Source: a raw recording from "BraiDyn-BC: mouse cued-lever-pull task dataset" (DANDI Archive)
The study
25 water-restricted, head-fixed mice were trained over 15 sessions to pull a lever with the right forelimb after a tone for water, while calcium activity was imaged across the dorsal cortex. Rest and sensory stimulation under anaesthesia were also recorded. The collection was made to relate cortex-wide activity to movement and to changes in behaviour during learning.

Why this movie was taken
It is one of many recordings, an awake resting session after training day 7, with the mouse satiated, the lever free and no tones or rewards. Male VGluT1-Cre::Ai162 mouse, 117 days old; GCaMP6s in excitatory neurons, seen through intact skull as population signal, not single cells. Olfactory bulbs at top, visual cortex at bottom, left hemisphere on the left. Left panel: blue-excited fluorescence, fixed contrast. Right panel: blue minus violet dF/F against each pixel's 25th percentile in the clip, -4.5% (black) to +30.6% (white); some blood-flow signal may remain on vessels. A 59.4 s excerpt, 199 frames about 0.3 s apart, each averaging 9 raw frames, so faster changes are blurred. Scale not recorded. Lever pulls at 5.8-7.7, 34.5, 36.6 and 37.1 s; no licks detected. Load-sensor body movement (2 s means; 1 = session average) is highest at 6-8 s (4.4), 16-18 s (2.9) and 36-38 s (2.6).

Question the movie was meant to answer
How does activity across the dorsal cortex vary over time and between regions in an awake mouse at rest, and how, if at all, does it relate to spontaneous movement and lever pulls?

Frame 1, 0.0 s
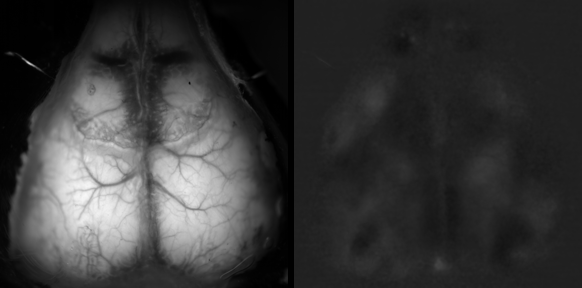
The dorsal cortex of an awake, head-fixed mouse is viewed through intact skull, from the olfactory bulbs back past the frontal motor areas and somatosensory cortex to the visual areas, with the superior sagittal sinus dividing the hemispheres. Excitatory neurons carry GCaMP6s. When they spike, calcium enters and the indicator brightens within tens to hundreds of milliseconds, then decays more slowly, so each patch reports pooled activity of many cell bodies and their processes. Haemoglobin absorbs the light, which is why the branching vessels look dark over the fluorescent tissue.

In other awake mice, resting cortex is rarely silent: callosal and thalamic connections make matching areas of the two hemispheres fluctuate together, and movement and arousal can drive broad activation. Here the mouse is satiated, with no tones or rewards, so the test is whether such activity arises spontaneously and follows its own movements and lever pulls.

At this moment the cortex is quiet, with most areas near their 25th-percentile level. Left anterolateral frontal cortex is slightly raised, as is a patch of right parietal or medial somatosensory cortex with a weaker left partner, while patches of posterior lateral cortex on both sides sit slightly below baseline. The small posterior midline spot lies over the venous sinus and may be residual blood-flow signal.

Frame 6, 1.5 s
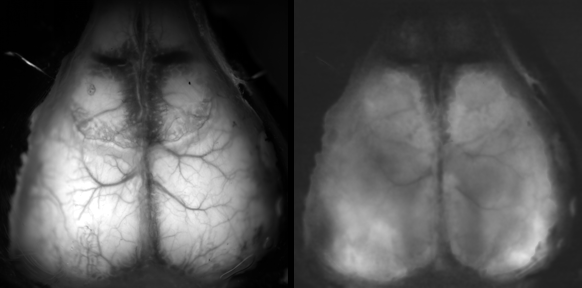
Excitatory neurons across nearly the whole dorsal cortex become active together, ending the quiet state in about a second. At first the activity is local: the paired parietal or medial somatosensory patches stand out at 0.3 s while surrounding cortex sinks below baseline. Left posterolateral, probably visual, cortex rises briefly at 0.6 s without its right partner. By 0.9 s both frontal areas and the medial strips beside the midline are rising weakly, and by 1.2 s both hemispheres have jumped, then hold through 1.5 s.

The strongest signal is in posterolateral cortex on both sides, frontal cortex is also high, and central somatosensory cortex lags. The olfactory bulbs barely change, arguing against a uniform illumination shift, and the jump is faster than blood flow usually follows activity.

The first listed lever pull is over 4 s away, so pulling cannot be the trigger. An arousal shift carried by thalamic and neuromodulatory inputs is plausible, but a small movement such as whisking is not excluded.

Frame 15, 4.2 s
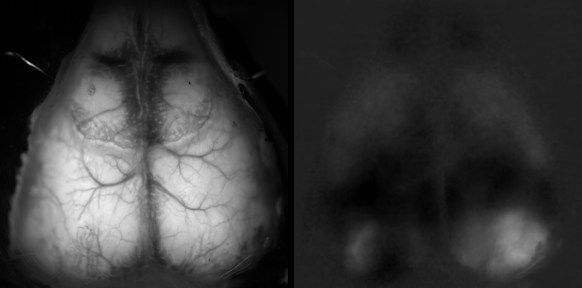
The shared burst breaks up, and posterior cortex then fires almost alone in a much stronger event. Most of the cortex falls back by 1.8 to 2.4 s, about as fast as GCaMP6s decay allows, so broad firing probably stopped abruptly. Left posterior, probably visual, cortex reactivates first at 2.4 s, and at 2.7 s both sides jump to about 30% above baseline, against 19% in the burst, saturating the display mostly on the left. Frontal cortex stays at or just below baseline, so this is not another shared burst. An eye movement, a change in visual input or an internal event could cause it; no stimulus is listed and the eyes were not reported. The signal falls to about 20% at 3.0 s and 10% at 3.3 s. By 4.2 s the right side has rebounded broadly, while only a small left patch is active, so the paired areas are not locked together.

The olfactory bulbs, nearly silent during the burst, rise with the visual event and peak together at 3.0 to 3.3 s, then subside. Mitral and tufted cells express VGluT1, so a sniffing bout is plausible, though breathing was not reported. Anterolateral frontal and lateral strips rise as a pair at 3.6 s, perhaps with facial movement.

Central somatosensory and parietal cortex dips below baseline, through reduced firing or residual haemoglobin absorption. All this precedes the first listed pull.

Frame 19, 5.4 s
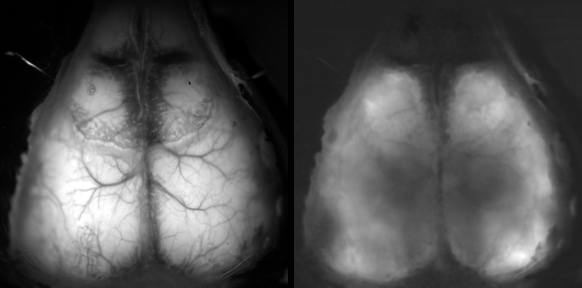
Excitatory neurons across both hemispheres become active together again, this time about 0.7 s before the first listed lever pull. The posterior visual activity fades from 4.5 s, and lateral somatosensory patches on both sides are still depressed at 4.8 s. By 5.1 s nearly the whole cortex has jumped, and it climbs further by 5.4 s. The raw fluorescence brightens too, while the olfactory bulbs, already about 2% below baseline at 4.8 s, do not share the jump and only return to baseline, so a general illumination change is unlikely.

Anterolateral frontal cortex, the lateral margins and right posterolateral cortex are strongest, with central parietal or medial somatosensory cortex lagging, much as in the burst at 1.2 s. Since that burst had no pull, this pattern is not specific to pulling. A bright left frontal focus could include motor drive to the right forelimb, but the right side is nearly as active. Probably arousal, preparation or early body movement recruits the cortex; 2 s movement averages cannot separate these.

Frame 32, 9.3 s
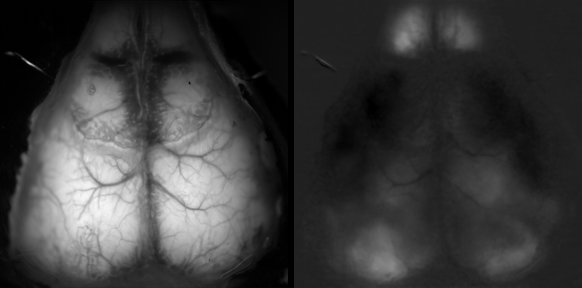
The cortex switches from the broad burst to a movement-related pattern as the lever pull runs (5.8 to 7.7 s) and body movement peaks. By 6.0 s posterior cortex has fallen while frontal cortex stays high, and the central parietal or medial somatosensory patches, which lagged at 5.4 s, now rise. They peak around 7.2 s with paired lateral patches, probably through limb and body feedback plus motor drive. The left patch is slightly ahead from 6.0 to 6.6 s, as expected for a right-forelimb pull, but at the peak the core of the right patch overtakes it (about 25% against 20%), so wider body movement probably contributes. The midline signal over the sinus lasts from 6.0 to about 7.8 s, the duration of the pull, and is probably brain motion or blood flow.

As the pull ends, frontal cortex fades first, its anterolateral part sinking below baseline by 8.7 s, through reduced firing or residual haemoglobin absorption; the central patches fade later. The olfactory bulbs and visual cortex, left stronger, are active from 8.1 s and persist at 9.3 s. They were also active together around 3 s, suggesting a recurring state, perhaps with sniffing.

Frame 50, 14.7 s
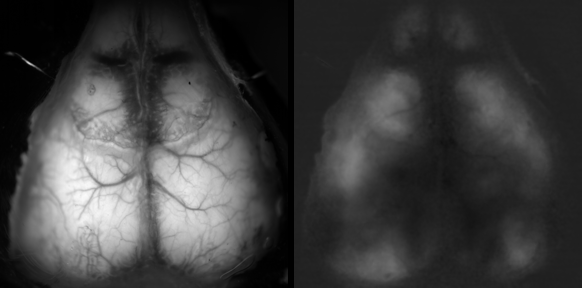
After a brief lull, the cortex swings from posterior to frontal and lateral activity with no lever pull. The olfactory bulbs and most of the cortex quieten by 10.2 to 11.1 s, leaving weak visual signal and the right central patch. At 12.0 s the bulbs and visual cortex brighten together again, the third such pairing, which supports a recurring shared state, though not its cause.

By 12.9 s this fades while frontal cortex begins to rise and the central parietal or medial somatosensory patches fall below baseline. Both frontal areas are strong at 13.8 s; by 14.7 s a left lateral focus joins them, probably face or whisker somatosensory cortex, and right visual cortex and the bulbs partly recover. Bulb and visual activity also gave way to frontal and lateral activity around 3.6 s, but not after 9.3 s, so the order is not fixed.

Facial movement or arousal is a plausible driver. Frontal activation clearly does not require a pull, and it precedes the 16 to 18 s movement peak.

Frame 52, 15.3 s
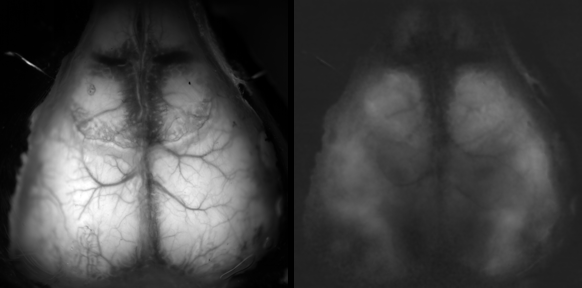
Excitatory neurons across both hemispheres fire together in a third broad burst, this time with no lever pull nearby. The frontal and lateral activity present at 14.7 s expands within one frame, so that by 15.0 s nearly the whole cortex is raised. It peaks in both frontal areas and along the lateral margins, now strongest in the right lateral focus, probably face or whisker somatosensory cortex, rather than the left. Central parietal or medial somatosensory cortex reaches only about half the frontal level, and posterior medial, probably retrosplenial, cortex is weaker still. The olfactory bulbs hardly change.

By 15.3 s more than half the signal has gone. The first burst fell at about the same rate once it ended; what differs is that this one has no plateau. That suggests a brief synchronous volley, after which calcium clearance and indicator decay set the fall, though it is quick for GCaMP6s, so brain motion or residual blood-flow signal may contribute.

The burst comes just before the 16 to 18 s movement peak, so a shared arousal drive or movement onset is plausible; 2 s averages cannot show which came first.

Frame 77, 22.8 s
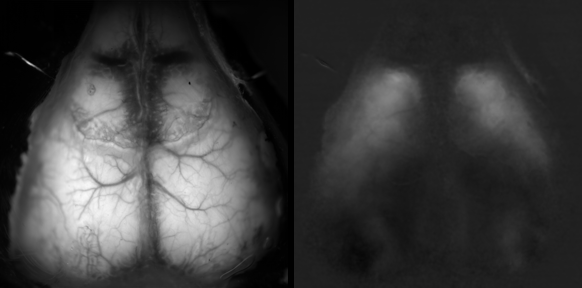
The cortex runs through nearly the same sequence that followed the first pull, but now without a pull, which points to general body movement or arousal as the driver. The burst has faded by 15.9 s. During the 16 to 18 s movement peak, left visual cortex lights up by 16.5 s, with the midline signal over the sinus returning briefly, again probably brain motion or blood flow. By 17.7 s visual cortex and the olfactory bulbs are strong on both sides, and the central parietal or medial somatosensory patches are raised. The right patch is stronger, as late in the earlier episode, so that bias does not need a right-forelimb pull.

Anterolateral frontal and lateral cortex, most active in the burst, drop well below baseline at 17.7 s, through reduced firing or residual haemoglobin absorption, and recover by 19.2 s. Bulb and visual activity outlasts the movement peak, then wanes to near quiet at 20.4 s.

At 21.0 s both frontal areas and the lateral, probably face or whisker, foci fire abruptly (15 to 18%, left lateral brightest) while visual cortex and the bulbs stay near baseline, then fade within about 0.6 s. Frontal activity returns at 22.2 s and again at 22.8 s, so frontal-lateral networks can fire in brief repeated volleys, with no pull or listed movement peak.

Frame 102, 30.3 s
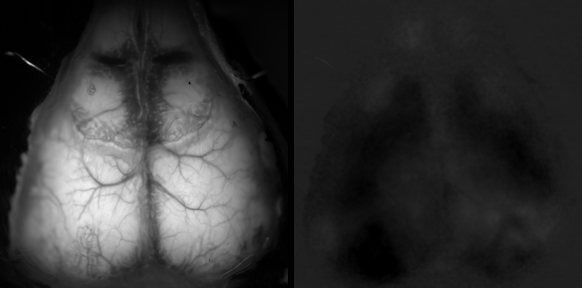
Excitatory neurons fire in four broad bursts with no pull and outside the listed movement peaks, so neither a pull nor a large movement is required; smaller movements remain possible. The frontal activity at 22.8 s spreads along the lateral margins into posterior cortex and peaks at 23.7 s, sparing the central parietal or medial somatosensory patches. The burst at 15.0 s also followed frontal and lateral activity, so this may be a recurring lead-in.

By 25.2 s the burst has broken up, leaving a strong left band, probably visual areas bordering primary visual cortex, with little right partner. At 25.8 s both frontal areas and lateral foci fire strongly (about 16%) while visual cortex stays low, so the frontal-lateral network can also fire without the rest. A full burst follows at 27.0 s, strongest in left visual and lateral cortex, with the bulbs modestly raised. By 27.9 s frontal and somatosensory cortex is below baseline.

Two more bursts, at 28.8 and 29.4 s, are only 0.6 s apart and recruit central cortex about as strongly as frontal cortex. The probable primary visual cores drop out: weaker than their surround at 28.8 s on the left, at about baseline at 29.4 s and near -4% on both sides at 29.7 s. By 30.3 s the left core is still deeply depressed, through reduced firing or residual haemoglobin absorption, so visual areas do not act as one unit.

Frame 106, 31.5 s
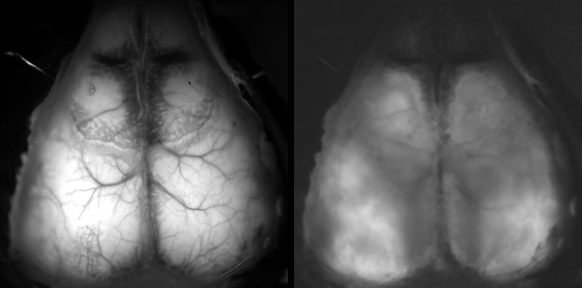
Excitatory neurons across both hemispheres fire together in another broad burst, about 2.1 s after the last peak and about 3 s before the next listed pull. Right posterolateral, probably visual, cortex first flares alone at 30.6 s and fades by 30.9 s, while left lateral and visual cortex stays below baseline. At 31.2 s activity emerges at separate sites, mostly on the left: frontal cortex, a lateral focus that is probably face or whisker somatosensory cortex, and a ring around the depressed visual core. By 31.5 s the whole cortex has jumped, so frontal and lateral activity again leads, here by only one frame.

Left posterolateral cortex is strongest, while central and posterior medial cortex lags and the bulbs change little. The left core, which had dropped out of the last burst, now rises almost as far as its surround (about 19% against 20%). Its earlier silence was therefore temporary, and its depression at 30.3 s did not prevent strong firing about a second later. A shared arousal input could ignite both hemispheres, with local excitability setting the left bias; a small movement remains possible.

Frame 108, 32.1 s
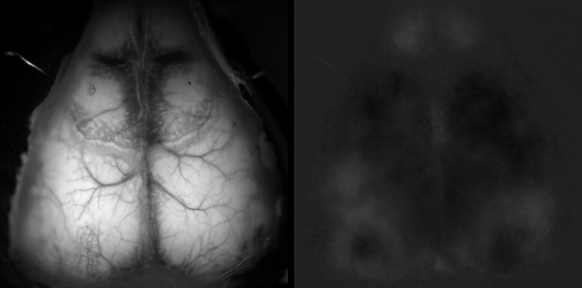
The burst is over almost as soon as it peaked. Excitatory firing drops across both hemispheres, with much of the signal gone by 31.8 s, and frontal and central cortex is below baseline by 32.1 s, deepest in right frontal and lateral areas. A full return in 0.6 s is fast for GCaMP6s, so, as at 15.3 s, a brief volley probably ended abruptly, with residual haemoglobin absorption or brain motion possibly deepening the fall.

The left lateral focus and the cortex surrounding the visual core on both sides outlast the rest. The cores themselves drop to just below baseline on both sides. The left core had risen almost with its surround at the peak, so the difference lies in how quickly these areas fall, though vascular effects could contribute.

The olfactory bulbs, which barely took part, edge up to about 2% as the cortex falls, so light alone did not drive the drop. They also rose after the first burst, but not after the one at 15.0 s, so a rebound is not a fixed sequel. No listed pull occurs until 34.5 s.

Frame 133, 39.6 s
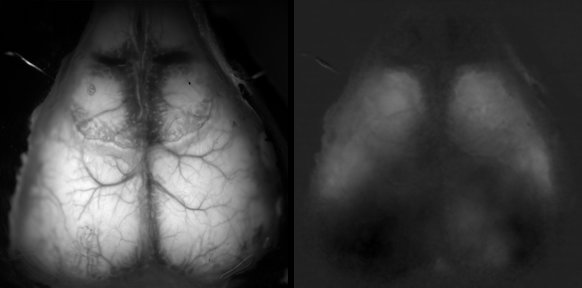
Excitatory activity passes through the same post-movement pattern twice around three lever pulls. At 32.7 to 33.3 s the central parietal or medial somatosensory patches, olfactory bulbs and visual cortex, left stronger, are raised while anterolateral frontal cortex is depressed, and body movement is above average. A broad bilateral burst then peaks at 34.2 s, 0.3 s before the 34.5 s pull, strongest in frontal and right lateral cortex. Midline signal over the sinus returns with the pull, probably from brain motion or blood flow.

By 34.8 to 35.4 s the central patches are active, the right about 13% at its core against 8% on the left, while anterolateral frontal cortex sinks to about -4%. A right focus lingers at 36.0 s, so it is probably in part an aftermath of the 34.5 s pull rather than preparation for the next. Pulls at 36.6 and 37.1 s bring back the sinus signal, and both central patches peak together at 37.5 to 37.8 s, consistent with limb and body feedback plus motor drive; anterolateral frontal cortex again dips by 38.1 s. Central, bulb and visual activity with a frontal dip also followed the first pull, so this aftermath recurs.

Frontal and lateral cortex join the bulbs briefly at 38.4 s, and the cortex is near quiet by 39.0 s. At 39.3 s both frontal areas and lateral cortex fire abruptly (frontal about 20%) while lateral visual cortex sinks below baseline, deepest on the left; by 39.6 s this has more than halved.

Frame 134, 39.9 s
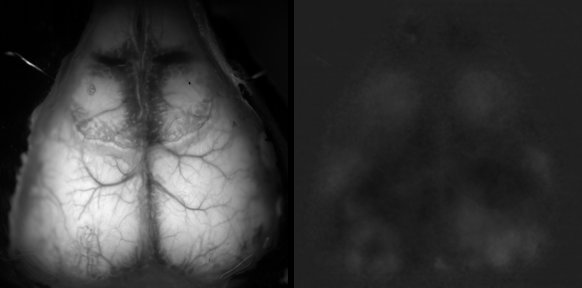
Frontal and lateral excitatory neurons finish the brief volley that peaked at 39.3 s, while visual cortex begins to recover. Frontal signal falls to about 2% from 9% one frame earlier and 20% at the peak, and the lateral strips shrink to faint remnants. Firing therefore probably stopped soon after the peak, and what fades now is mainly calcium clearance and indicator decay. The fall is still quick for GCaMP6s, so residual haemoglobin absorption or brain motion may add to it.

Lateral visual cortex moves the opposite way, which argues against a uniform light change. The left side climbs from its dip to slightly above baseline around a weaker core, and the right medial activity spreads laterally. Blood-flow signal usually changes more slowly, so the left dip was probably at least partly reduced firing that has now resumed.

Somatosensory and parietal bands sit slightly below baseline, and the olfactory bulbs stay quiet, so this is not yet the paired bulb and visual state. The last pull was 2.8 s earlier, so an internal state change or small movement is likelier than pulling itself.

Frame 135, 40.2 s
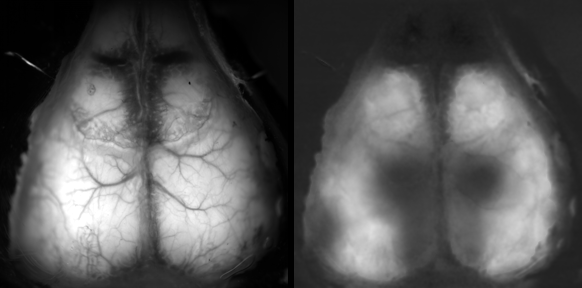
Excitatory neurons across both hemispheres fire together in another broad burst, rising from near baseline within one frame, 3.1 s after the last listed pull and outside the listed movement peaks. Both frontal areas, the lateral margins and posterolateral visual cortex are strongly active (17 to 21%). The left visual core, weaker than its surround at 39.9 s, now joins in fully, so sparing of that core is not a fixed feature of bursts.

Central parietal or medial somatosensory cortex rises much less: a compact right core and a broader left zone stay well below the rest, perhaps partly lit by scatter from active neighbours. These patches were active around the pulls, so limb feedback is an unlikely main driver; a shared arousal input that recruits them weakly is plausible. Posterior medial cortex and a left far-lateral patch also lag.

The olfactory bulbs stay just below baseline and hardly change, arguing against a light change. Frontal and lateral cortex had fired in its own volley 0.9 s earlier, but that had nearly vanished just before the burst, so it does not lead continuously into it.

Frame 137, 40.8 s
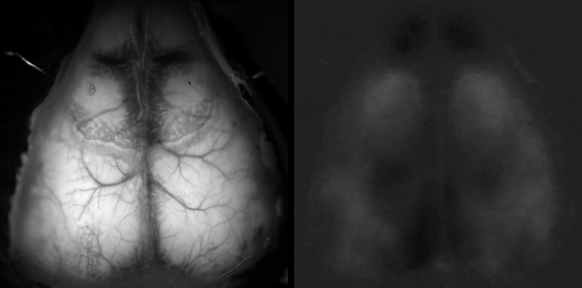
Excitatory neurons have largely stopped the shared firing, and the burst dies away mostly in place rather than breaking up into new regional activity. At 40.5 s the signal has roughly halved in frontal areas, the lateral margins and visual cortex alike. Such a proportional first step suggests that firing ended almost everywhere at once, leaving calcium clearance and indicator decay. Areas then part: by 40.8 s frontal cortex keeps nearly a quarter of its peak, lateral cortex somewhat less, and visual cortex under a tenth. The whole decline is quick for GCaMP6s, and haemoglobin absorption may add to it, perhaps more over posterior cortex.

Frontal cortex keeps the most signal, with weaker lateral and posterolateral remnants. Central parietal or medial somatosensory cortex is back at about baseline and posterior medial, probably retrosplenial, cortex has slipped slightly below it. These areas were weakly recruited, so reduced firing or spreading blood-flow signal is likelier than rebound from strong local activity.

The olfactory bulbs sink a little further, without the small rise seen as the cortex fell at 32.1 s, so bulb rebound does not reliably accompany the end of a burst.

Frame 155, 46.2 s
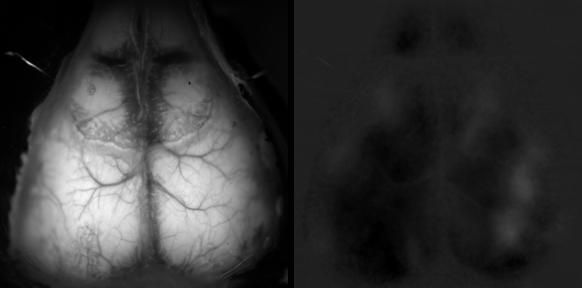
Cortical activity alternates between posterior, shared and frontal-lateral patterns with no listed pull or movement peak. At 41.4 s posterior and lateral cortex is deeply depressed on both sides, while anterolateral strips stay faintly active as a pair. Visual cortex, right stronger, begins to recover at 42.0 to 42.6 s, and by 42.9 to 43.2 s almost the whole cortex has joined a broad burst (mean about 10%), strongest in visual cortex. Here posterior activity leads, so frontal and lateral cortex is not the only route into a burst. The signal is gone by 43.8 s.

At 45.0 s both frontal areas and lateral, probably face or whisker, cortex fire strongly (frontal about 16%) while posterior cortex stays near or below baseline, so strong frontal activation need not spread into a cortex-wide burst. Facial movement or arousal is plausible; faint vessel outlines suggest some added brain motion or blood flow. The bulbs are slightly raised from 44.4 to 45.3 s, so their activity is not tied to strong visual activity.

By 46.2 s most cortex is depressed, deepest in left posterolateral areas, while a right lateral-to-visual strip is active without a left partner. Callosal coupling therefore does not force matching activity; local or lateralised input probably sustains the strip.

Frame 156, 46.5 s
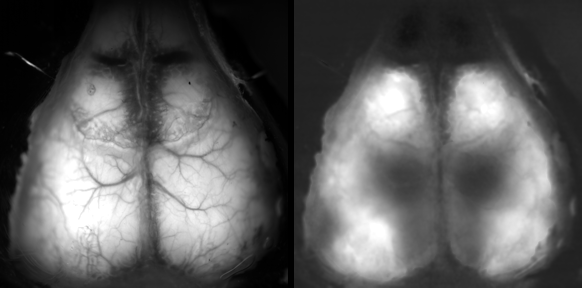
Excitatory neurons across both hemispheres fire together in one of the strongest bursts so far, rising within one frame from a largely depressed cortex. The right lateral-to-visual strip was the only clear activity beforehand, yet left posterolateral, probably visual, cortex, which was the most depressed, is now among the strongest areas. Its preceding quiet was therefore not lasting inexcitability, and the strip did not set the burst's side.

Both frontal areas and the lateral margins are also strongly active, while paired central parietal or medial somatosensory cores rise only slightly above baseline. A left far-lateral patch and posterior medial cortex lag as at 40.2 s, so bursts share a similar regional pattern. The olfactory bulbs stay below baseline.

The last pull was over 9 s earlier and no listed movement peak coincides. A shared arousal input or small movement is plausible. In some other mouse lines with widespread cortical GCaMP6, brief interictal-like events occur, and this movie cannot exclude them.

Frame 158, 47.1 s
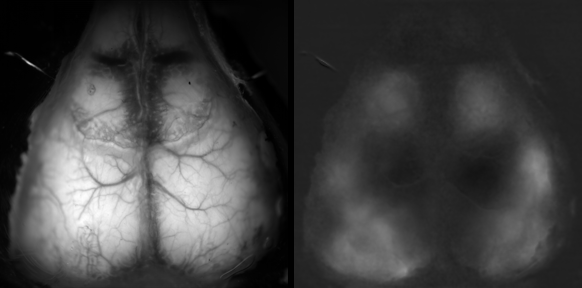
Excitatory neurons end the shared burst within about 0.6 s, but areas do not fade in step. Both frontal areas lose signal first, dropping sharply by 46.8 s while posterolateral, probably visual, cortex stays bright, and are only modestly raised by 47.1 s. In the burst at 40.2 s frontal cortex kept the most signal, so the order of decay is not fixed.

The strongest remnant is now the right lateral focus, probably face or whisker somatosensory cortex, with only a faint left partner. It lies along the strip active before the burst, so the same lateralised input probably outlasts the shared drive. Left visual cortex again shows a weaker core inside a brighter surround.

Central parietal or medial somatosensory cores, barely recruited, sink below baseline, deepest on the right. Faint vessel outlines there suggest that blood-flow signal or slight brain motion contributes alongside any reduced firing. The olfactory bulbs only return to about baseline, again without a clear rebound.

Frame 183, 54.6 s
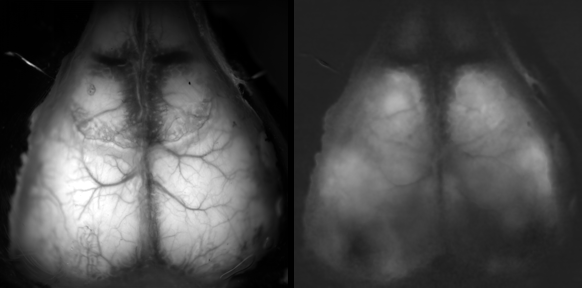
Excitatory neurons alternate rapidly between frontal-lateral volleys and cortex-wide bursts, separated by short depressions, with no listed pull or movement peak. At 48.0 s both frontal areas and the lateral, probably face or whisker, foci fire (frontal about 20%) while visual cortex is depressed. At 49.2 s a strong burst takes in nearly the whole cortex, after left visual cortex led from 48.6 s; the bulbs rise modestly with it. By 50.7 s frontal and lateral cortex has sunk to the floor of the display, with only a left central parietal or medial somatosensory patch standing out, perhaps from a small right-limb movement.

From that depression another burst rises within one frame at 51.0 s, greatest in posterolateral cortex, with the right central core again weak. By 52.2 s nearly the whole cortex is below baseline again, now deepest in the visual areas that had been most active. This favours activity-linked suppression or delayed haemoglobin absorption, yet neither prevents firing within a second.

Frontal-lateral volleys follow at 52.8 s and 53.7 s (frontal about 20 and 17%) while visual cortex stays depressed, with a brief low at 53.4 s between them. At 54.6 s frontal and lateral cortex is active once more, with central areas moderately raised. The left visual core stays weaker than its surround, so recovery is regional, and the repeated returns may reflect arousal or facial movement.

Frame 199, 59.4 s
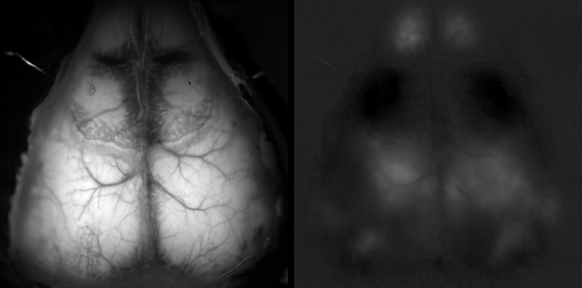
Excitatory neurons pass through one more cortex-wide burst and one more frontal-lateral volley, then shift to central activity, with no listed pull or movement peak. The frontal-lateral activity at 54.6 s becomes a burst by 55.5 s. Frontal cortex is strongest, the left visual core has recovered, and the right central core is again weak. Firing has largely stopped by 56.1 s, while the olfactory bulbs stay slightly raised.

Anterolateral cortex is below baseline from about 56.4 to 57.3 s, yet frontal and lateral areas are active again at 57.9 s, with the lateral focus first brighter on the right, and peak at 58.2 s with frontal cortex at about 20% and visual cortex near baseline. By 59.4 s the anterolateral areas are deeply depressed. Since they had just fired strongly, the dip fits the falls that followed earlier bursts, through reduced firing or lingering haemoglobin absorption.

Both central parietal or medial somatosensory patches, the bulbs and small visual foci are now active, much as at 17.7 s, perhaps with limb movement and sniffing, although the listed movement is below average. Across the clip, most bursts occur away from pulls, favouring internal state or small movements as drivers.

